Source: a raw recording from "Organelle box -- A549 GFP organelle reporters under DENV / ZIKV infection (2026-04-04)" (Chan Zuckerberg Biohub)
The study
Live human lung adenocarcinoma cells (A549), each well carrying one GFP-tagged organelle marker, were imaged in 3D on a spinning-disk confocal, uninfected or infected with Dengue or Zika virus, to follow organelles and cell state over time.

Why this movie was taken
It is one of 8 uninfected control fields of the PNPLA2 line (well A4), for comparison with 9 Dengue fields (A5) and 9 Zika fields (A6). Fields of one well may overlap and are not independent replicates. No virus was added here. Left panel: GFP-tagged PNPLA2, listed as a lipid droplet marker, as a maximum projection that may not span the cells' whole depth, shown with gamma 0.7 and fixed contrast; the brightest parts can saturate. Right panel: label-free phase of the same field, one plane. No nuclear, membrane or infection marker is shown. Five frames, at 0, 6, 12, 18 and 24 h after the first; cells can move, divide or detach unseen between them. 0.352 µm per pixel. Bleaching, drift and focus are not corrected.

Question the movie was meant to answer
Without virus, what do the PNPLA2-GFP signal and the cells' number, shape and arrangement do over 24 h, if anything?

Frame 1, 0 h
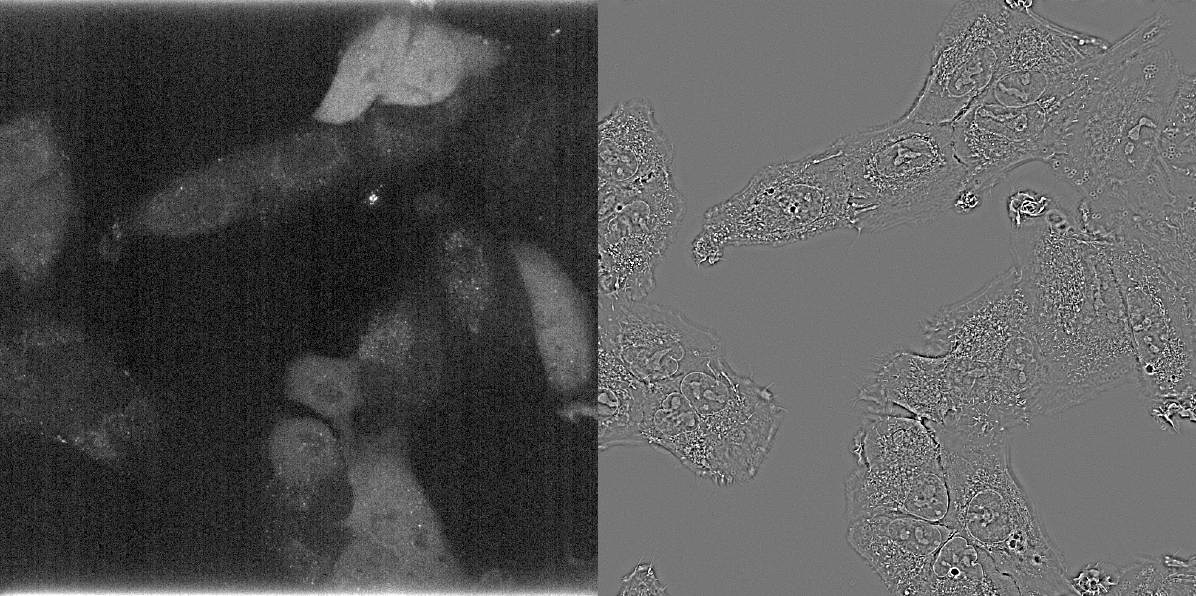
PNPLA2, also called ATGL, is the lipase that starts triglyceride breakdown. In other cells it docks on lipid droplets, where the coactivator ABHD5 (CGI-58) stimulates it and G0S2 restrains it, and it frees fatty acids for oxidation, membrane synthesis and signalling. Because flaviviruses are known to draw on host lipid stores (Zika virus shrinks droplets in hepatoma cells [PMC9667116]), this uninfected field asks how the enzyme's distribution and the A549 cells drift on their own over 24 h.

The cells start sub-confluent, as flattened epithelial islands and chains that leave about 40% of the substrate bare. In phase they show intact nuclei with prominent nucleoli and granular cytoplasm, and none is clearly rounded for mitosis. A few small, refractile bodies at island margins are probably debris or dead-cell remnants.

PNPLA2-GFP varies strongly between neighbours. A pair at the top and an elongated cell at the right carry a bright, diffuse signal, while others barely exceed background, so expression probably differs from cell to cell. Much of the tagged protein seems not to be bound to droplets. In a fairly bright cell beside the lower-right gap, the haze is as strong over the nucleus as around it and dips over nucleoli, so part of it is probably nuclear. Tagged full-length ATGL has a nuclear pool in hepatoma cells, which shrinks when oleate is supplied [PMC7316345]; cleaved GFP would look similar. Small puncta, clearest in the dimmer cells of the central island, are plausibly droplet-bound enzyme, but no lipid dye confirms that, and haze may hide puncta in brighter cells.

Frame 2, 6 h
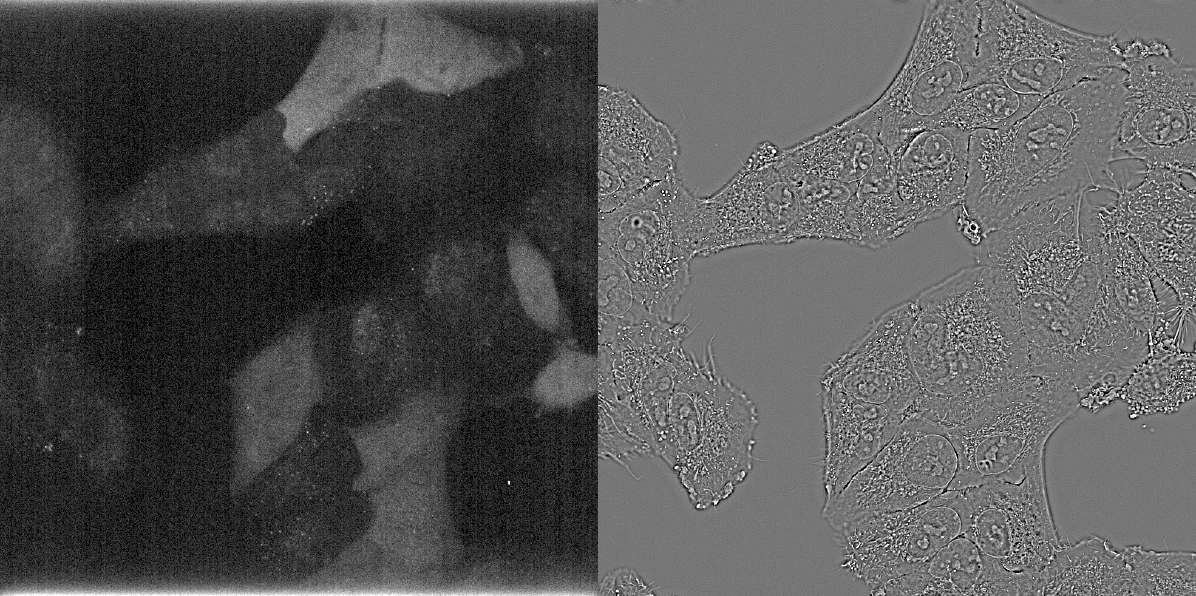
The A549 cells behave like a healthy, motile epithelium, spreading, joining islands and probably dividing. The upper chain, whose tip ended on bare substrate, now reaches the left-hand island, and the central island has broadened with smooth, taut free edges, probably reflecting actomyosin tension. Where the chain held two nuclei, five now sit, four of them as small, close-set pairs that look like recent daughters. Beside the lower-right gap, the fairly bright cell with one nucleus is now two abutting cells of equal PNPLA2-GFP brightness, as expected if a division shared the protein out. No unambiguous mitotic figure was caught, and cells may also have migrated in.

PNPLA2-GFP stays mostly diffuse and uneven between neighbours. The bright top pair has stretched along the chain and dimmed by about a third, plausibly because the protein is spread through thinner cells or turned over. General bleaching is unlikely, since the fairly bright cells at the central island's left edge keep their brightness; focus could contribute. The elongated bright cell at the right is now a shorter spindle beside a compact bright cell; that could be division, but a bright edge was already there at 0 h, so entry from outside is as likely.

Puncta now cluster near the lower margin of the upper chain and persist in dim central cells. They could be droplet-bound lipase, but show no field-wide shift onto droplets.

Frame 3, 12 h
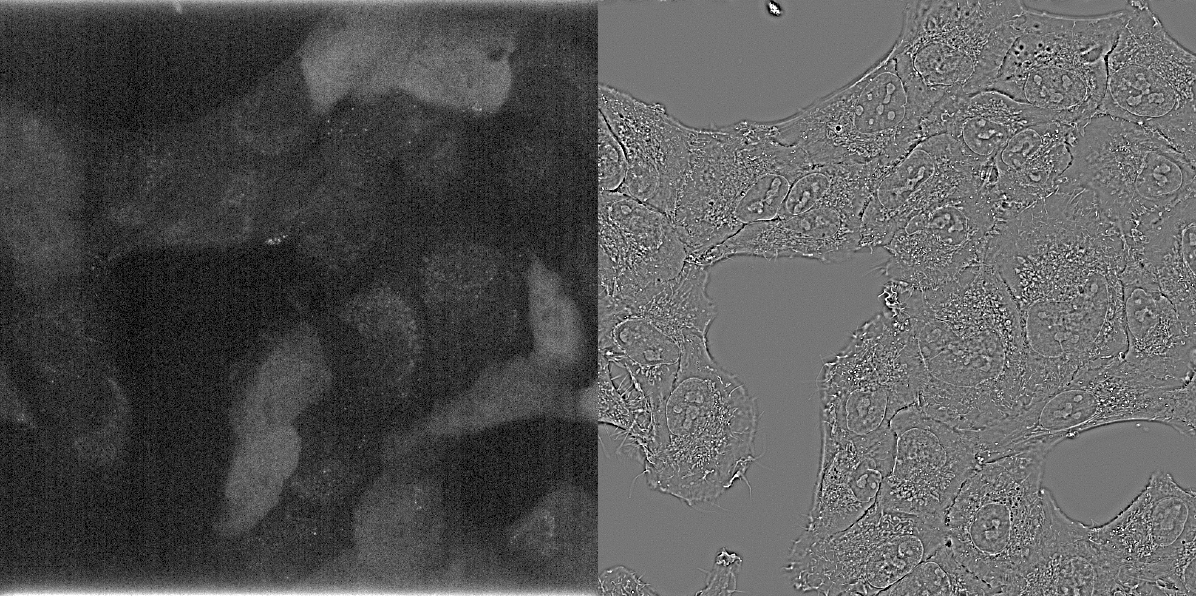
The A549 sheet keeps closing up: cells spread and shift into bare substrate, which falls to about a fifth of the field, so the gap between upper chain and central island shrinks and their junction broadens. A long, moderately bright cell now lines the arc of the lower-right gap. It is most likely one of the two equally bright cells that bordered this gap at 6 h, now stretched along its rim, because its brightness is similar and that cell is no longer in its old place. The brighter compact cell probably still sits at the right margin, where an edge of the same brightness remains. Close-set nuclei in the upper chain suggest recent divisions, but no mitotic figure is visible.

At the central island's left edge, the bright PNPLA2-GFP area now resolves into two cells of unequal brightness; phase already suggested two nuclei there at 6 h, so new division is not required.

In dim central and left-island cells, PNPLA2-GFP forms clearer perinuclear crescents, some finely punctate, where phase cytoplasm is granular. The two central cells wrap these around nuclei 25 to 32 µm across, against roughly 13 to 18 µm in two measured neighbours, so they are probably polyploid. Droplet-bound lipase or ER is plausible, but flattening or focus may simply expose it. Bright cells stay diffuse, so no population-wide recruitment is evident.

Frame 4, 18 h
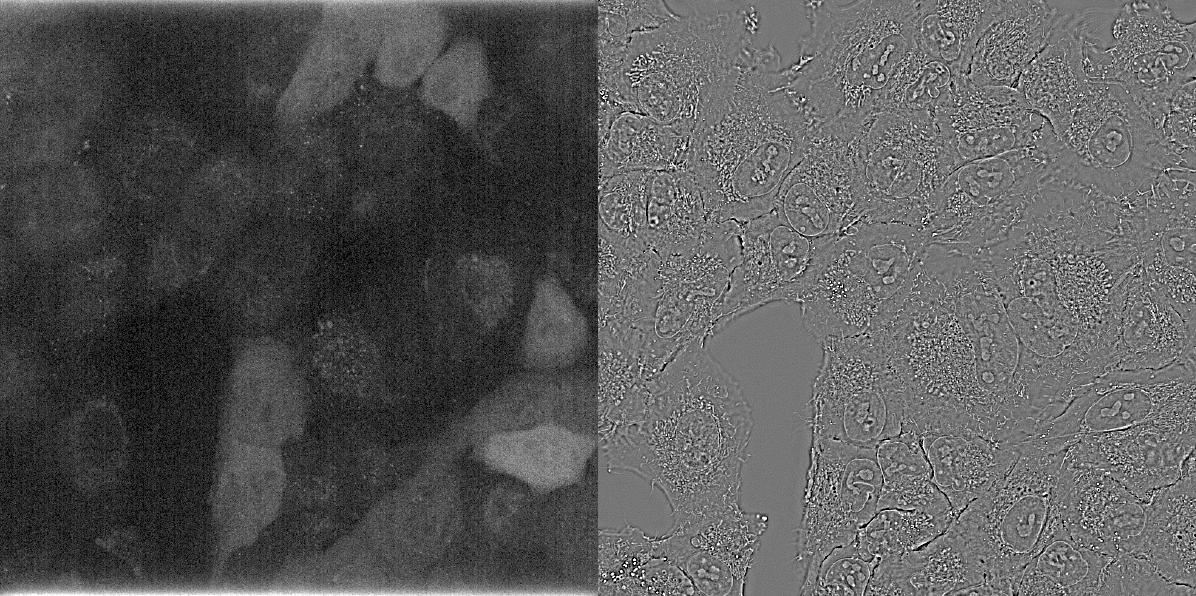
The A549 cells have nearly closed the sheet, leaving about 5% bare: the lower-right gap and most of the upper-left bare area are now covered, and the central opening has narrowed to a channel. Migration and spreading probably did most of this. More, tightly packed nuclei also fit proliferation, though I see no clear mitosis.

A very bright PNPLA2-GFP cell now occupies the former lower-right gap, beneath the dimmer arc-lining cell. It probably moved in from the right margin, where a bright edge showed at 12 h, and is likely the compact bright cell first seen there at 6 h. The bright top patch now resolves into three cells, by separation or division.

In two dim central cells, PNPLA2-GFP has gathered into compact juxtanuclear clusters over phase-granular cytoplasm, one including a few larger bodies. Droplet clustering or growth is plausible; lysosomes or focus are alternatives. Bright cells remain diffuse, and their haze still covers the nucleus and dips over nucleoli, so much of their protein is probably free of droplets, perhaps because expression exceeds available droplet surface.

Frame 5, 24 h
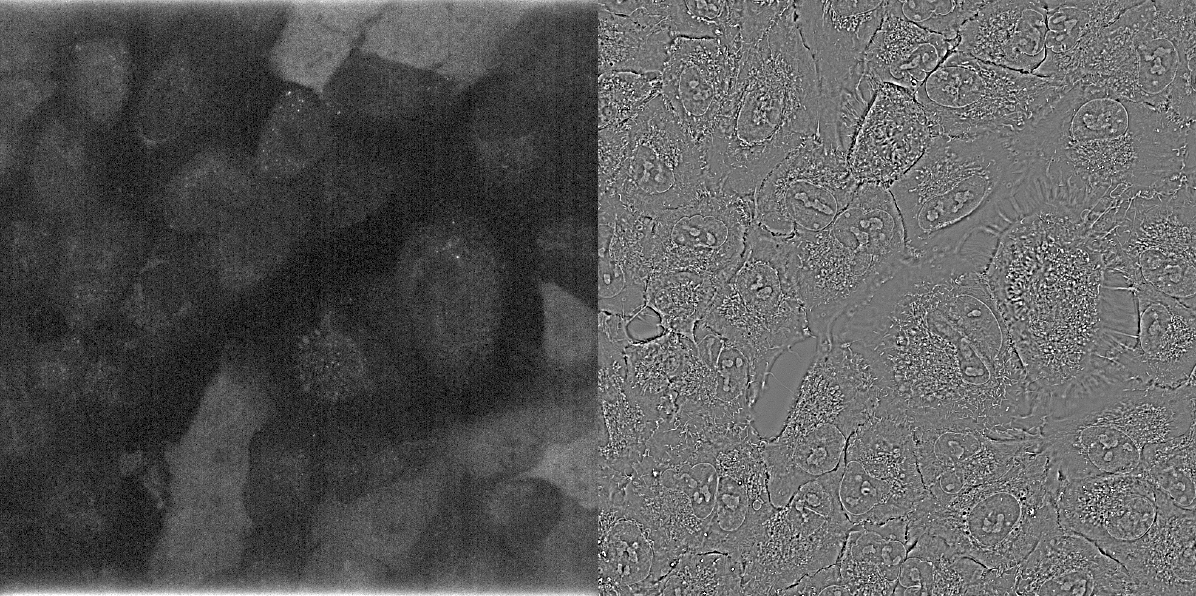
The A549 cells have almost completed the sheet: the central channel is now a short slit, with one tiny hole remaining at the left. Migration did much of this, because the PNPLA2-GFP-bright pair beside the channel has moved across it and spread. The bright top cells now meet along straight shared borders and are brighter than at 18 h, so their earlier dimming was not simply irreversible bleaching.

Two coarsely granular cells, upper centre and right centre, are probably rounding up for mitosis. Both have lost the nuclear outline and nucleoli that phase shows in most neighbours. The right one, whose large nucleus was outlined at 18 h, has drawn its granular body in to about 40 by 60 µm. Radial streaks around it resemble the retraction fibres that adherent cells leave as they round at mitotic entry [PMC9106588]. Without a DNA marker, contraction that puts the nucleus out of focus remains possible.

That right cell's PNPLA2-GFP has spread from its juxtanuclear cluster into haze with few puncta, whereas the central cell keeps both its nucleus and its cluster. Mitotic scattering of organelles through a thicker cell is the simplest reading; lipolysis or focus could also explain it. Bright cells stay diffuse, and the haze again fills their nuclei except over nucleoli, as at earlier times. That could be a droplet-free pool of the lipase as well as cleaved GFP.

Over 24 h without virus, then, cells crowd to near-confluence, while lipase distribution fluctuates cell by cell without a field-wide shift.

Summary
PNPLA2 (ATGL) starts triglyceride breakdown. In other cells it works at the lipid droplet surface, where ABHD5 activates it and G0S2 restrains it. At 0 h the A549 cells form separate islands, and PNPLA2-GFP level differs strongly between neighbours. Bright cells hold it diffusely, while some dim cells show puncta. By 6 h the upper chain reaches the left island and probable daughter pairs appear; by 12 h its junction with the central island has broadened. Bare substrate falls from about 40% at 0 h to 20% at 12 h and 5% at 18 h, and at 24 h only a slit and a tiny hole remain. Migration and spreading are evident from changing shapes and positions. Paired small nuclei and a cell replaced by two of equal brightness point to division, and at 24 h two granular cells without nuclear outlines are probably entering mitosis. In some dim cells, PNPLA2-GFP forms perinuclear crescents at 12 h and compact juxtanuclear clusters at 18 h. At 24 h one cluster persists, while the other cell, probably rounding, has mostly haze. Bright cells stay diffuse, so distribution changes cell by cell.

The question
Partly answered. Phase at 0 to 24 h clearly shows that uninfected cells approach confluence, change neighbours and remain largely attached and spread, without widespread death; three other uninfected fields of this well also fill in. Nuclei visible in the field roughly double, from about 20 to about 40, but six-hour gaps cannot fully separate division from immigration. PNPLA2-GFP stays heterogeneous and mostly diffuse in all five frames, with local clustering at 12 to 24 h. Bright puncta in dim areas show no trend although more of the field is covered, so there is no field-wide move to puncta. Some cells dim, others hold steady and the top group brightens again, so general bleaching is not the main cause; spreading, turnover, division and focus remain. One field without a droplet dye cannot establish droplet change or lipolysis, and crowding must be considered when comparing infected wells.

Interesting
1. Bright cells stay diffuse, whereas puncta and clusters show best in dim cells. Droplet binding sites may be saturated, droplets may be few because extra lipase consumes them, or haze may hide puncta; the pattern is moderately certain, the cause is not. Sorting cells by GFP level, adding a droplet dye and loading oleate would test this.

2. Two dim central cells with very large, probably polyploid nuclei gather signal over granular cytoplasm at 18 h, then differ at 24 h. One keeps its nucleus and cluster, while the other loses its nuclear outline, draws in amid retraction-fibre-like streaks and disperses its cluster. Mitotic rounding is the likeliest reading, with moderate confidence; droplet remodelling, lysosomes or focus are alternatives. Minute-scale 3D imaging with droplet, lysosome and DNA dyes, with and without atglistatin, would help.

3. In bright cells at all times, the haze is about as strong over the nucleus as around it and dips over nucleoli seen in phase. Some tag is therefore probably nuclear, with moderate confidence because projection can overlay cytoplasm. It could be cleaved GFP, but full-length ATGL also has a nuclear pool, which shrinks with oleate in hepatoma cells [PMC7316345]. Single optical sections with a nuclear dye, oleate loading and an anti-GFP blot would decide.

